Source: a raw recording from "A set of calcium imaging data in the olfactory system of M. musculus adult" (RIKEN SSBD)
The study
Two-photon GCaMP imaging in living adult mice of sensory neuron cell bodies, their axon terminals in olfactory bulb glomeruli, and mitral/tufted cells, comparing activity during nasal airflow and during odors at several dilutions.

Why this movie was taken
It is one trial of a concentration series (amyl acetate, ethyl hexanoate, blanks) in a tracheotomized mouse. GCaMP3 (brighter when calcium rises) is in mitral/tufted cells, inferred to be dendrites in glomeruli. Odor: amyl acetate 1:300 (inferred from the label). Artificial sniffing, one cycle per 0.6 s (inferred). Stimulus times are not recorded; onset at about 55 s is inferred from signal timing in sampled trials of the series, and the offset is not given. Both panels show the same 473 x 24 µm strip, 0.66 µm per pixel. Top: fluorescence (gray, gamma 0.8, lightly smoothed). Bottom: dF/F against the 48-53 s mean (4 µm blur, detector offset not subtracted): black no change, red +30%, yellow +80%, white +150% or more, blue -25%, cyan -50%. 202 frames, each the mean of 3 scans, 0.109 s apart, 48.0 to 69.8 s of a 73 s recording. No motion or bleaching correction.

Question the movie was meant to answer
Does mitral/tufted cell calcium change during sniffing and around the inferred odor time and, if so, where, when and in which direction?

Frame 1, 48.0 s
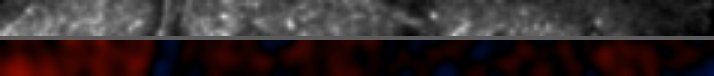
Mitral and tufted cells, the output neurons of the olfactory bulb, carry the GCaMP3 here, and the fine bright texture is probably their apical dendrite tufts packed into several neighbouring glomeruli. In each glomerulus, sensory axons sharing one odorant receptor release glutamate onto these tufts. Depolarization and spikes spreading back into the tuft let calcium in, while periglomerular and granule cell inhibition holds it down. Sensory neurons are known to respond to airflow pressure as well as odor, so artificial sniffing alone can drive this circuit about every 0.6 s. The trial asks how amyl acetate, expected near 55 s, changes that ongoing activity, and whether glomeruli are excited or inhibited.

For now the cells are in their pre-odor state, with resting calcium high enough to show the neuropil, broken by dark gaps that are probably vessels or spaces between glomeruli. Activity is already uneven: the tufts in the end territory beyond the sharpest gap sit modestly above their own 48-53 s mean, while most others are close to theirs. This could be one phase of a sniff-locked rhythm or a spontaneous fluctuation, and one frame cannot separate them. The small decrease in the gap itself is unreliable, because dim pixels exaggerate noise and slight movement.

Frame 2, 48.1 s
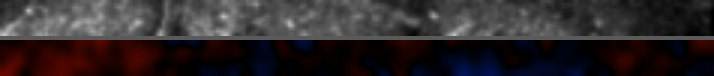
The tufts in the end territory stay modestly above their own baseline for a second frame, while those across the sharpest gap hover near theirs or just below. That persistence makes a real, shared calcium elevation in this territory more likely than single-frame noise. It does not show ongoing firing, because GCaMP3 fluorescence typically takes several hundred milliseconds to decay and would outlast a burst that ended before 48.0 s.

Beyond the second dark gap, the tufts dip slightly below baseline in patches. Falling calcium between sniff-driven inputs could do this, as could periglomerular inhibition, but the dip averages only 1-2% and is about as small as the frame-to-frame flicker. Sideways tissue movement is an unlikely cause, because the dendritic texture stays in place to within about 0.1 µm. The decrease inside the sharpest gap has largely gone, which supports treating it as unreliable. A sniff rhythm can be claimed only if these differences recur about every 0.6 s.

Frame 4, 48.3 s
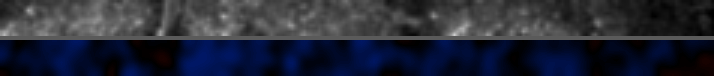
Calcium is probably falling across most of the mitral and tufted cell tufts, in several glomeruli at once. The decline is staggered: tufts beyond the second gap were already low, those between the gaps dropped next, and the end territory lost its elevation and then slipped slightly below its mean. The patchy dip noted at 48.1 s now looks less like local inhibition and more like the early part of this shared decline.

A common fall fits the trough between sniff-driven inputs: glutamate release from sensory axons wanes, firing drops, and calcium is pumped out and buffered. Sitting below the mean need not mean active inhibition, because the 48-53 s average includes any sniff peaks. Glomeruli could differ in timing through receptor-specific sensitivity to airflow, but that is a guess.

The end territory falls by about 10% within 0.2 s. GCaMP3 can follow a change this quick: its fluorescence decays in about 0.22-0.25 s in beating heart cells [PMC4630588]. The dendrites do not visibly shift sideways, and uniform movement would not stagger the decline, although a small focus change cannot be excluded. A rebound over the next few hundred milliseconds would favour a sniff rhythm.

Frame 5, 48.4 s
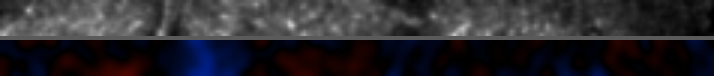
Most tufts return to or slightly above their own mean within one frame, in the end territory and in the half of the middle territory nearer the second gap; those beyond the second gap are mixed. A new sniff-driven volley of glutamate, arriving as the previous calcium load drains, would explain this rebound. The preceding dip spanned about two frames and several territories while the tissue held still in plane, so a shared trough between inputs explains it better than movement or flicker.

The tufts just beyond the sharpest gap behave differently, staying about 7-9% low while their neighbours recover. They may belong to one glomerulus whose input arrives later, or whose mitral and tufted cells are held down by periglomerular inhibition; both are guesses. Persistence over several frames would favour slower or suppressed activity, while recurrence every 0.6 s would favour a glomerulus-specific sniff phase.

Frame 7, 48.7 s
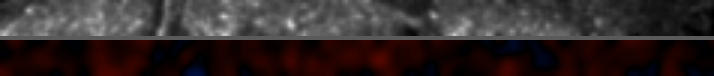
The mitral and tufted cells probably receive another weak sniff-driven input: calcium rises modestly in the tufts of the end and middle territories at about 48.5 s, to about 7%, then eases by 48.7 s but stays slightly above their means. Tufts beyond the second gap follow more weakly and patchily. The end territory was last raised at 48.0-48.1 s, so the spacing is near 0.6 s, but one repeat does not establish a rhythm. The rise lasts more than one frame in several territories without a sideways shift of the dendrites, so a shared input is more plausible than movement.

The tufts just beyond the sharpest gap recover last, still partly low at 48.5 s and near or slightly above their mean by 48.7 s. That argues against lasting suppression and fits delayed input or brief periglomerular inhibition, both guesses. This is still pre-odor activity.

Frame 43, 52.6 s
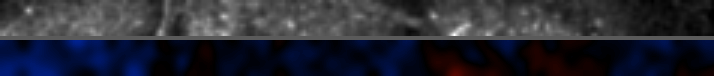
The mitral and tufted cells are still in their pre-odor, sniff-driven state. Since 48.7 s, calcium has risen and fallen in most territories about once every 0.60 s, by roughly 4-6% either side of the mean, so the rhythm suspected earlier is now established at the expected sniff rate. The present low calcium in the end territory is a trough in that rhythm, not lasting suppression. In the latest cycle, calcium was broadly low at 51.9 s. It rose first in tufts beyond the second gap at 52.0 s, spread across most territories by 52.1-52.2 s, then fell again. Tufts beyond the second gap are partly rising again now, about one sniff later.

The tufts just beyond the sharpest gap peak last, at 52.2-52.3 s, and stay raised while their neighbours fall. They also follow the rhythm less tightly, with slower fluctuations of their own. A compact territory with its own timing looks like one glomerulus; receptor-specific airflow sensitivity or local inhibition could set the delay, though that is a guess. Uniform movement would not easily produce this sequence, and the dendrites show almost no sniff-locked sideways shift.

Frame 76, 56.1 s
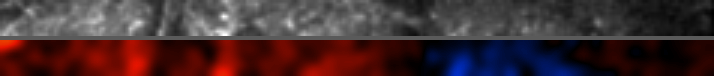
The mitral and tufted cells have probably begun responding to amyl acetate, and glomeruli differ in both timing and direction. At about 55.2 s the tufts just beyond the sharpest gap switch from below baseline to clearly raised, and a small patch at the outer edge of the end territory brightens by 55.4 s. The rest of the end and middle territories stay low at that time, with the peak expected from the pre-odor rhythm blunted or missing. One sniff later they are recruited: the middle-territory tufts rise at 55.6-55.7 s and the end territory peaks at 55.8-55.9 s, near +30% and locally well above, far larger than its earlier sniff peaks. Both ease by 56.1 s but stay raised. Odor-driven glutamate release on top of airflow input would explain this; the one-sniff lag could reflect receptor affinity, rising odor concentration or early local inhibition.

Tufts just beyond the second gap rose first before odor; from about 55.3 s they recover only partly and stay below baseline. Lateral inhibition through periglomerular cells, or reduced sensory drive, could do this. Simultaneous dual-color imaging elsewhere found that calcium suppression in mitral and tufted cells is nearly always accompanied by less glutamate input [PMC8059884], which favours reduced drive. A focus shift could contribute, but opposite changes in neighbouring territories argue against it as the main cause.

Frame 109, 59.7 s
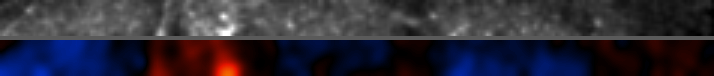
The mitral and tufted cells have moved from a broad early excitation to a sorted pattern, probably during continuing odor, though its offset is unknown. The broad excitation lasted about four sniffs: the end and middle territories peaked again at 56.4-56.5 s, at least as strongly as before, then more weakly near 57.0 and 57.6 s. By about 58.5 s the end territory had fallen mostly below its mean. Fading over successive sniffs fits sensory neuron adaptation or growing inhibition; onset-only and adapting responses are also seen in the glutamate input to these cells [PMC8059884].

Tufts just beyond the sharpest gap hold raised calcium through the latest sniff, about +40-50% at the core, while the rest of the middle territory has returned to near baseline. Their compact, sustained rise fits a glomerulus whose receptor binds amyl acetate, with GCaMP3 summing successive sniff volleys. Tufts in the dimmer tissue at the far end also stay slightly raised, whereas those beyond the second gap stay low. Inhibition or weaker sensory input could cause the decreases; uniform bleaching could not explain opposite signs.

Sniffing still modulates the tissue: the end territory is least low near 59.4 s, between deeper lows at 59.1 and 59.7 s, while the sustained group peaks slightly later, cautiously supporting its delay.

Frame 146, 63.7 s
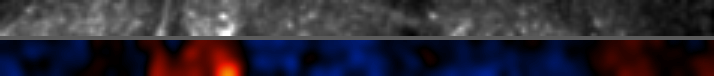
The mitral and tufted cells keep a glomerulus-specific response, but the pattern around it changed in several places at about 61 s. Until then the end territory and the tufts beyond the second gap stayed low and the dimmer far tissue stayed raised. At 61.0-61.2 s the middle territory rises briefly, and over about one sniff the end territory and the tufts beyond the second gap return to swinging around their means while the far tissue loses much of its elevation. A shared change like this, about 6 s after the response began, could be odor offset, though no stimulus record confirms it. The recovery shows that the earlier lows were not bleaching.

The tufts just beyond the sharpest gap continue regardless, reaching their highest calcium at 61.8 s and again at 63.1-63.2 s, when much of the group exceeds +30% and the core averages about +60%, locally near +80%. They then settle lower, well short of that peak by 63.7 s. Clearing odor, receptor adaptation or ordinary variation could explain the drop. Their 63.1-63.2 s peak follows the end territory's at 63.0 s by 0.1-0.2 s, so it fits a late response to the same sniff.

The rest of the middle territory drops below its mean after 61.5 s and stays mostly low. Lateral inhibition, weaker input or a slight tissue shift could contribute.

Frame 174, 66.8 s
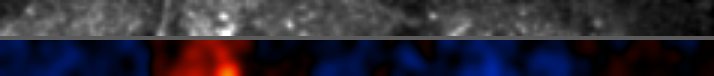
The mitral and tufted cells' selective response is waning while the shared sniff rhythm, which never stopped, continues across glomeruli. Since 63.7 s the tufts just beyond the sharpest gap have carried much less calcium than at their peak and no longer hold it high through the whole cycle: outside the core they fall to near baseline at 65.8 s and again at 66.3-66.4 s, then surge at 66.7 s, locally above +30%, and ease slightly. Only the core stays clearly raised throughout, swinging between about +15 and +40%. Odor clearing, receptor adaptation or growing inhibition could let calcium drain between volleys, but no recorded offset separates these.

The sequence resembles the pre-odor one: tufts just beyond the second gap begin recovering at 66.3 s, the end and middle territories peak near 66.5 s, and the selective group peaks last, which supports its delay. The rest of the middle territory now rises above its mean at sniff peaks, after staying lower around 62-64 s, so a steadily growing bleaching loss does not explain its earlier low. Release from inhibition, returning airflow drive or drift remain possible. Tufts beyond the second gap are low again by 66.8 s, so their recovery is brief.

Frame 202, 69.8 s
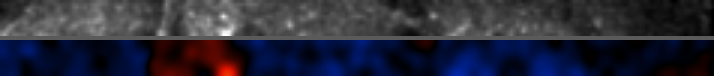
The mitral and tufted cells are now driven mainly by sniffing again, with only a residue of the selective response. The tufts just beyond the sharpest gap kept a strong response until about 67.3 s, then dropped: by 67.8 s most of the group was near baseline. They dip slightly below it at 69.3-69.4 s, except for the core, which stays about +10% or more. They then rise to a 69.7 s peak weaker than at 66.7 s and ease by 69.8 s. Calcium draining almost fully between volleys suggests less sustained glutamate input, probably from odor clearing or adaptation.

The order holds: tufts beyond the second gap approach baseline at 69.4-69.5 s, the end territory swings from clearly low at 69.3 s to raised at 69.6 s, and the selective group peaks last. This recurrence strengthens its delayed timing.

The rest of the middle territory averages only about 1-3% below its mean and touches it at 69.5-69.6 s. A deficit this small could be lingering inhibition, bleaching or drift. The strip along the sharpest gap stays raised; a shift of a few tenths of a micrometre could contribute, as could active processes at the edge of the responding glomerulus.

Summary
Mitral and tufted cells combine sensory-axon glutamate with local inhibition in each glomerulus, and GCaMP3 reports the resulting calcium. Before odor, calcium in most tufts rose and fell by about 4-6% every 0.60 s, as airflow drive would predict. At about 55.2 s the tufts just beyond the sharpest gap switched from below baseline to clearly raised, while most of the end and middle territories missed or blunted their expected peak. One sniff later these joined in, peaking at 55.8-55.9 and 56.4-56.5 s and fading over about four sniffs. Tufts beyond the second gap stayed low from the start.

By 59.7 s excitation was confined mainly to the selective group. Its core kept building, locally to near +80% around 61.8 and 63.1 s, as expected if volleys arrive faster than GCaMP3 decays. At about 61 s the surrounding territories changed together: the low ones recovered and the far tissue lost much of its rise, possibly marking odor offset. The selective response outlasted this by about 2 s, weakened from 63.3 s and dropped again after 67.3 s, leaving only the core clearly raised. Odor clearance or adaptation could explain the waning.

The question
Yes, with limits on cause. Sniff-rate calcium changes are clear before odor and continue throughout; a blank trial of the same field shows the same 0.60 s period, and the tissue barely moves in plane. Around the inferred odor time calcium rises in the selective group (from 55.2 s, for many sniffs), in the end and middle territories (55.6 to about 58 s) and weakly at the far end (to about 61 s). It falls beyond the second gap (about 55.3-61 s). The blank has no such large transient in the end and middle territories, but its selective group also drifts up by about 20% around 56.5-58.5 s, so that group alone is not proof of odor. Amyl acetate at 1:8100 repeats the selective rise, the brief end-territory response and the decrease beyond the second gap, which makes odor the likely cause. Decreases of a few percent after 61.5 s are less secure, because the blank drifts by similar amounts. Stimulus times and sniff phase were not recorded.

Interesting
1. Neighbouring tufts keep their own sniff phase. On average before odor, those beyond the second gap peak about 0.07 s before the end territory, the middle about 0.04 s before, and the selective group about 0.06 s after; the same order appears before odor in all five trials examined. Receptor-specific airflow sensitivity or inhibition could set this. Confidence is high in the order and low in the cause; recorded sniff phase and axon-terminal imaging would test it.

2. The selective group's core and outer part diverge. The outer part holds a fluctuating plateau until about 63 s and then halves, while the core climbs to that time and drains more slowly. A similar split appears at 1:8100. This could reflect different cells, compartments within one glomerulus or two adjoining glomeruli. I am fairly confident of the difference, not its cause; axon-terminal labelling or sparse labelling of single cells would help.

3. Suppression beyond the second gap starts with the response and largely lifts near 61 s, so bleaching does not explain it. Lateral inhibition is one candidate, but elsewhere such calcium suppression nearly always accompanied reduced glutamate input [PMC8059884]. Confidence in a real decrease is moderate; simultaneous glutamate imaging and local GABA receptor block would separate the causes.

